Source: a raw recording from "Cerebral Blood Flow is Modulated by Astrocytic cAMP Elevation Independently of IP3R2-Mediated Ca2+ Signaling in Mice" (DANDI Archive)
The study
The authors ask whether a rise in cAMP in mouse cortical astrocytes changes blood vessel diameter, and whether this needs calcium release through the IP3 receptor type 2 (IP3R2). In the study, a blue-light-driven cAMP-making enzyme (bPAC) was expressed in astrocytes; IP3R2 knockouts and startle or whisker stimulation serve as comparisons.

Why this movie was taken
It is one of many recordings, from a startle-stimulus session in a female IP3R2-knockout mouse, 14 weeks old. Somatosensory cortex is seen from above with a one-photon macroscope. A red astrocytic calcium indicator brightens as calcium rises; vessels are dark and single cells are not resolved. Left: fluorescence. Right: smoothed change from the first 30 s (grey none, white brighter, black dimmer; -5% to +5%), with each pixel's slow trend removed. Raw imaging was 5 Hz; 10 frames are averaged into each movie frame, about 2 s apart, 0 to 370 s. Startle times are not stored, no blue-light pulse is listed, and whether the mouse was awake is not stated. Scale not recorded. Motion is uncorrected; blood volume, movement and bleaching also alter brightness. Brief events are blurred by averaging, and slow drifts are suppressed at right.

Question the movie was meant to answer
Does astrocyte calcium signal change during a startle session in a mouse lacking IP3R2, and if so, when and where?

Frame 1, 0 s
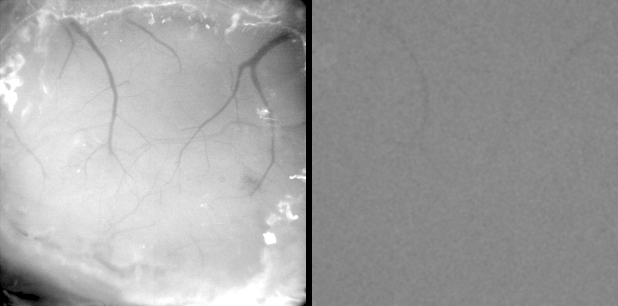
Astrocytes tile this somatosensory cortex, their fine processes contacting synapses and their endfeet wrapping the vessels, so they sit between neural activity and blood supply. The indicator reports their pooled calcium as a diffuse glow, crossed by branching surface vessels that look dark because haemoglobin absorbs light. From other work, startle makes locus coeruleus axons release noradrenaline across the cortex; astrocytic alpha-1 receptors then drive IP3 production, and IP3R2 releases calcium from the endoplasmic reticulum, giving a large, nearly synchronous rise. This mouse lacks that channel, so the session asks what remains. Calcium entry through the plasma membrane or other IP3 receptors could still give smaller signals, while noradrenaline can also raise cAMP through beta receptors, a pathway this indicator does not report directly.

At the outset the astrocyte population appears to be at rest: the change map is almost uniformly neutral, with no patch or wave of raised calcium. This frame belongs to its own 30 s reference, so neutrality means typical of that period, not low absolute calcium. Only the large vessel trunks are faintly dimmer than their average, which probably reflects slightly more blood or a small tissue shift rather than astrocyte calcium. The intensely bright, static patches near the edges do not indicate active cells.

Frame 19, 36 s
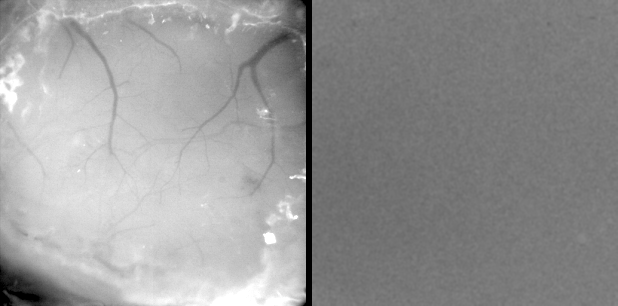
The astrocytes stay near rest, with no synchronous calcium surge: over these 36 s the tissue signal brightens very slightly by about 6 s, falls below its reference by about 18 s and then stays roughly level. The whole swing is only about 1%, and it is shared across the cortex rather than starting at a vessel or spreading from cell to cell. By 36 s one side is marginally dimmer, too weakly to count as a local response.

A small fall in astrocyte calcium could produce this, but so could slightly more blood absorbing light throughout the tissue, or residual bleaching. The faint dimming along the large trunks has gone by 6 s and is weakly reversed at 30 s, which fits small changes in vessel width or tissue position better than endfoot calcium. Because startle times are unknown, this quiet cannot yet be credited to the missing IP3R2; it may simply be baseline.

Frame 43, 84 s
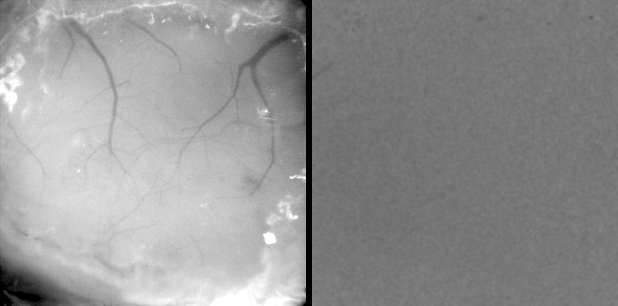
The astrocytes still show no large coordinated calcium rise, but the cortex brightens in a small, quick step. The tissue signal lifts by roughly half a percent between 36 and 44 s, reaching or slightly passing its reference, and most of that comes at once, between 36 and 38 s. It then slips back by 60 s and stays level to 84 s. The step is shared across the cortex, somewhat stronger on one side, with no visible starting point or front.

The timing is the interesting part: startle recordings from other mice in this dataset, two knockouts and one wild type, also brighten by a quarter to a third of a percent at 38 s. A scheduled stimulus probably causes it. A brief calcium rise that does not need IP3R2 could look like this, for instance calcium entering across the plasma membrane. A small, shared fall in blood volume would also let more fluorescence out, and the main vessels do not visibly change width, so neither is favoured.

A short dark streak develops beside the bright tissue at one margin from about 52 s, is clearest at 76 s and weakens by 84 s. Its thin shape beside a sharp contrast edge suggests slight tissue movement or a small vessel change, not astrocytes losing calcium.

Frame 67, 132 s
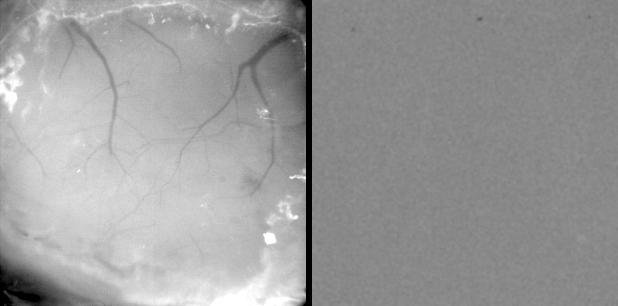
The cortex brightens in a quick step, not a slow lift: after staying about 0.4% below reference to 90 s, the tissue signal begins to recover at 92 s, then jumps by half a percent between 96 and 98 s. It averages about 0.3% above reference afterwards, apart from a small dip at 124 s. The step has no focus or front, and it comes 60 s after the one at 38 s. That spacing suggests startles delivered once a minute, though the record does not say so.

The rise is far below a startle-like surge through IP3R2. Weak calcium entry or release through other receptors could produce it, and so could a shared fall in blood volume. The step is larger in the cortex than in the bright patches at its margin, which counts against a simple lamp change.

The vessels follow the step. One trunk and its branch darken faintly at 100 to 102 s, just after the tissue jumps, so more haemoglobin probably lies in the light path. Both trunks are again faintly dark at 116 s and parts are slightly lighter at 124 s, which looks more like slow vasomotion than endfoot calcium.

The streak I described as weakening at 84 s returns, clear at 108 s, and is gone by 124 s, which favours movement or a vessel change.

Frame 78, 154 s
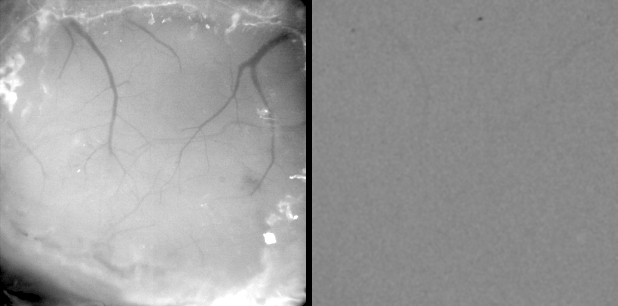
The astrocytes stay near rest, with no startle-like surge. The tissue signal sags by roughly a third of a percent from 132 s to about 140 s, stays low to 146 s and is back at its starting level by 154 s. The dip is shared across the cortex, with no focus or front, and is no larger than the earlier swings. It could be a slight, common change in calcium, blood volume or illumination.

As the tissue recovers, parts of the two large vessel trunks darken faintly together at 154 s. This resembles 124 s in reverse, when the trunks lightened as the tissue dipped. If both signals followed one shared change in blood volume, more blood should dim the tissue as well, so that explanation fits less well here. Slight vasomotion in the trunks or a small shift in tissue position or focus is more likely than endfoot calcium, though the vessels do not visibly widen. Without startle times, the quiet still cannot be called a failed response.

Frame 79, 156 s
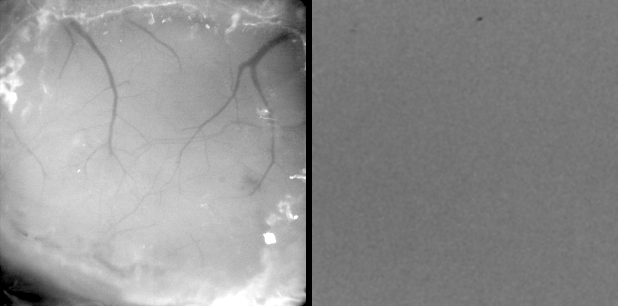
The cortex dims abruptly and almost as one: between 154 and 156 s the tissue signal falls by just under 0.8%, from above its reference to below it. This is the steepest step so far. The fall has no front or focus and is only slightly deeper on one side. It is the opposite of the calcium surge expected from startle-driven IP3R2 release.

A synchronous drop in astrocyte calcium this fast seems unlikely, because no raised calcium preceded it that could now be cleared. The intensely bright patches at the edge of the cortex dim almost as much as the cortex itself, by about 0.7%, unlike the step at 98 s, which was stronger in the cortex. A change in illumination or focus across the whole field is therefore the likelier explanation, although extra blood absorbing light across the tissue could still contribute. The trunks, faintly darker at 154 s, no longer stand out from the dimmed tissue, and no vessel visibly widens. Whether the dimming lasts will help separate these explanations.

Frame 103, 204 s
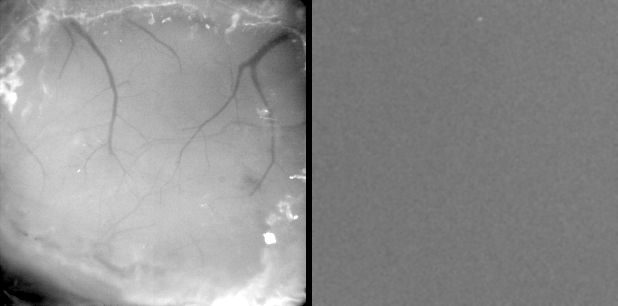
The astrocytes again show no startle-like surge, but a small vascular sequence follows the dip. The tissue signal regains about a third of a percent at 158 s, exactly 60 s after the step at 98 s, then falls back at 160 s as both large trunks and their branches darken faintly. Other mice, two of them knockouts, also step up or darken along their vessels at these same moments. This fits a once-a-minute startle that changes cortical blood: when trunks and tissue dim together, extra haemoglobin is a natural cause. A weak IP3R2-independent calcium rise could lie within the first brightening, but cannot be separated.

Recovery from the dip is uneven. The signal is back near reference by 164 s, drops again at 168 s, jumps by about half a percent at 170 s, peaks slightly above reference at 174 s, then sinks in stages to nearly the 156 s level by 204 s. The jump at 170 s is almost as large in the bright margin as in the cortex, which favours a change across the whole field over calcium. None of these shifts has a focus or front.

A tiny spot near the bright margin switches from dimmer to brighter than its reference between 172 and 180 s and stays so while the tissue declines, which suggests a small local shift rather than astrocyte calcium.

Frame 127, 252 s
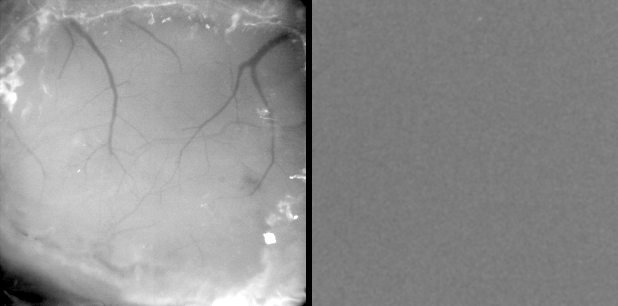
The cortex again brightens in one step on the minute. The tissue signal sinks to a low of about 0.65% below reference at 212 to 216 s, slightly deeper on one side, then jumps by 0.6% between 216 and 218 s, 60 s after 158 s. Half of that jump is lost by 220 s. Afterwards the signal recovers slowly to just above reference at 244 s and slips again by 252 s, all without a focus or front.

The vessels respond just after the jump. At 220 s both large trunks darken clearly for a single 2 s frame while the tissue also dims, and they are back by 222 s, with only a fainter return at 228 s. Trunks and tissue dimming together fit a brief influx of blood, or less oxygenated blood, after a startle. Endfoot calcium would brighten the vessel borders instead. One trunk measured for position and width neither shifts nor widens, so lateral movement is an unlikely cause.

The jump itself, which comes before the darkening, could be weak calcium entry or a moment of reduced blood volume. It remains far too small and short to be a startle surge through IP3R2.

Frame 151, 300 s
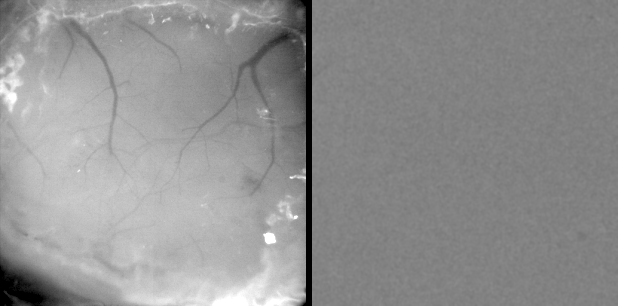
The astrocytes still show no startle-like surge. The tissue signal stays within about a third of a percent of reference throughout. It dips briefly at 258 s, settles near reference to 276 s, then steps up by about 0.3% at 278 s, 60 s after the last step, loses that at 280 s and regains it at 282 s. It then varies between slightly above and slightly below reference, with a mild dip around 292 s, and ends just above it at 300 s. No change has a focus or front.

The step at 278 s is the weakest of the once-a-minute series and barely exceeds the ordinary frame-to-frame variation, so only its timing makes it credible. The vessels behave in the same order as before: at 280 s one trunk darkens faintly as the tissue dims, which again fits a little more blood, or darker blood, in the light path. Weak calcium entry could add to the brief rise. If startle drives these steps, this reduced one may reflect habituation or a calmer state, but that is a guess.

Other faint trunk changes, darker at 284 s and lighter at 292 s, are about as small as the background variation and do not show blood shifting between trunk and tissue.

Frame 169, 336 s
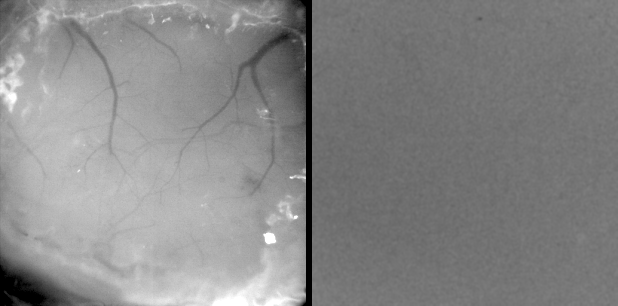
The astrocytes show no startle-like surge; instead the tissue signal slides into its deepest dip so far. It hovers around reference from 300 to 306 s, falls in small steps from 308 s, reaches a low of about 0.8% below reference at 330 s and has recovered about a third of that by 336 s. The fall is shared across the cortex with no focus or front. It is nearly even at its deepest, and by 336 s one side is slightly dimmer.

This fall takes more than 20 s, much slower than the abrupt dip at 156 s. A gradual rise in blood volume in small vessels could cause it, and so could a slow fall in resting astrocyte calcium; neither is separable here. The cortex dims somewhat more than the bright patches at its margin, so illumination alone is less likely. The large trunks barely differ from the surrounding tissue while this happens, so they give no clear sign of blood moving between trunks and small vessels.

The tiny spot near the bright margin that had turned brighter at 180 s is darker again by 312 s and stays so, probably reflecting a small local shift.

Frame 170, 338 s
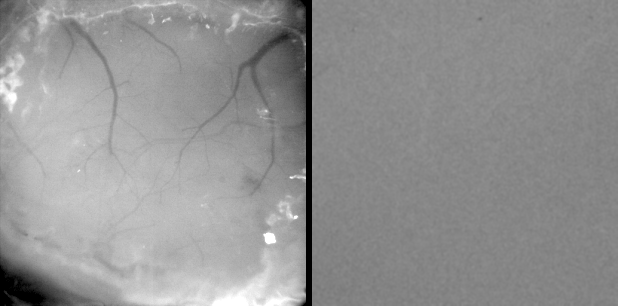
The cortex brightens abruptly and almost as one: between 336 and 338 s the tissue signal jumps by about 0.9%, from clearly below its reference to slightly above it. This is the steepest rise so far, stronger on one side but with no focus or front at this time resolution. It falls exactly on the once-a-minute series, after 38, 98, 158, 218 and 278 s, and other knockout mice recorded in startle sessions also jump at 338 s. A startle is therefore the likely trigger, although its time is not recorded.

Noradrenaline released by a startle would act this synchronously, so weak calcium entry or release through other IP3 receptors is possible. The jump mostly cancels the preceding dip and barely passes the reference, so it is not a large calcium surge. A rapid fall in blood volume would also let more fluorescence escape. A step in illumination alone fits poorly, because the cortex brightens nearly twice as much as the bright patches at its margin.

The trunks do not visibly change width or position. They brighten with the tissue, one stretch marginally more than its surroundings. Whether the signal keeps rising or falls straight back, and whether the trunks then darken as they did at 220 s, will help separate these possibilities.

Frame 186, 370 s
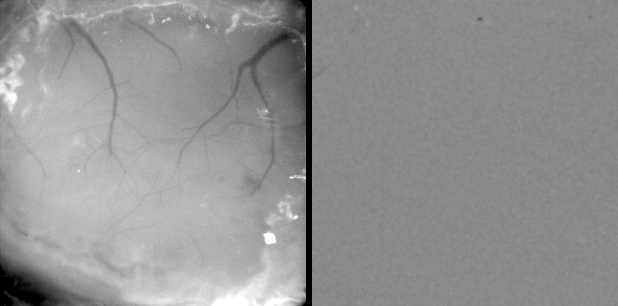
The vessels respond most clearly now: at 340 s, just after the jump at 338 s, both large trunks and several branches darken by about a third of a percent against the tissue, fade at 342 s and are nearly gone by 346 s. One trunk measured for width and position neither widens nor shifts, so more haemoglobin or less oxygen in the blood fits better than lateral movement.

The tissue brightening lasts. The signal wavers between 0.1 and 0.5% above reference and finishes near 0.4% above it at 370 s. A sustained, shared lift of this size could be weak IP3R2-independent calcium entry, or a lasting fall in small-vessel blood volume, and slow-trend removal adds uncertainty to its level. The thin dark streak and tiny dark spot near the margin persist, probably from slight local displacement.

Overall, this knockout cortex shows no large calcium surge, only swings of about 1% or less, with small steps once a minute. The missing surge cannot be credited to lost IP3R2: two wild-type startle recordings from this dataset, shown the same way, also show none, and one has similar minute-spaced steps. Elsewhere, astrocytes lacking IP3R2 keep small calcium signals that behaviour can still modulate (PMC12293227), so a weak remaining response is plausible.

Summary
Astrocytes link neural activity to blood supply: their processes contact synapses and their endfeet wrap vessels. From other work, an abrupt air puff raises noradrenaline and causes large astrocyte calcium rises (PMC6981284), with IP3R2 as the main store-release channel. Mice lacking it keep small calcium signals that behaviour can still modulate (PMC12293227).

The astrocyte population showed no large surge in 370 s. Its pooled signal made small, cortex-wide swings of about 1% or less. Six quick brightenings came exactly 60 s apart, at 38, 98, 158, 218, 278 and 338 s, by 0.3 to 0.9%. About 2 s after most of them the large trunks darkened faintly, most clearly at 220 and 340 s, without measurable widening or sideways shift in the trunk measured. The rises after 98 and 338 s lasted at least 25 s; others faded quickly. Between these came slow lows at 212 to 216 s and 330 s, and abrupt falls at 18 and 156 s. Those falls were nearly as large in the bright margin as in the cortex, so they may be illumination or focus.

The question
Yes, the signal changes, but weakly: once a minute, across the whole cortex and somewhat more on one side. Three other startle recordings (two knockouts, one wild type) step up and darken along their vessels on the same schedule; a second wild type barely does. A startle every 60 s is therefore the likely trigger, although no times are stored. Whether calcium causes the brightening is not shown, because blood volume and oxygenation also alter fluorescence, and such effects can be as large as sensor signals (PMC12119086). The two wild types show no larger surge than this mouse, so these recordings do not show that a startle surge needs IP3R2. Brief or very slow calcium changes could also be missed.

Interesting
1. The minute-spaced sequence, tissue brightening first and trunks darkening next, looks like a startle response with a vascular part. Confidence is high that it is timed and moderate that the darkening is blood. Stored startle times, the 5 Hz data and haemoglobin reflectance imaging would test this.

2. The brightening is stronger in the cortex than at the bright margin, so it is not simply lamp light. It could be weak, IP3R2-independent calcium entry or a brief fall in blood volume. Confidence in calcium is low. An alpha-1 blocker and a calcium-insensitive fluorophore would separate these.

3. The swings are slightly larger on one side. In another recording of this mouse, made with a blue-light pulse to drive bPAC, the cortex afterwards glowed about 10% above baseline on that same side and 3% on the other. That side may simply express more indicator. It also shows that this preparation can reveal a large signal, although some red indicators brighten under blue light without calcium (PMC4846379). Confidence is low; mapping indicator expression would help.

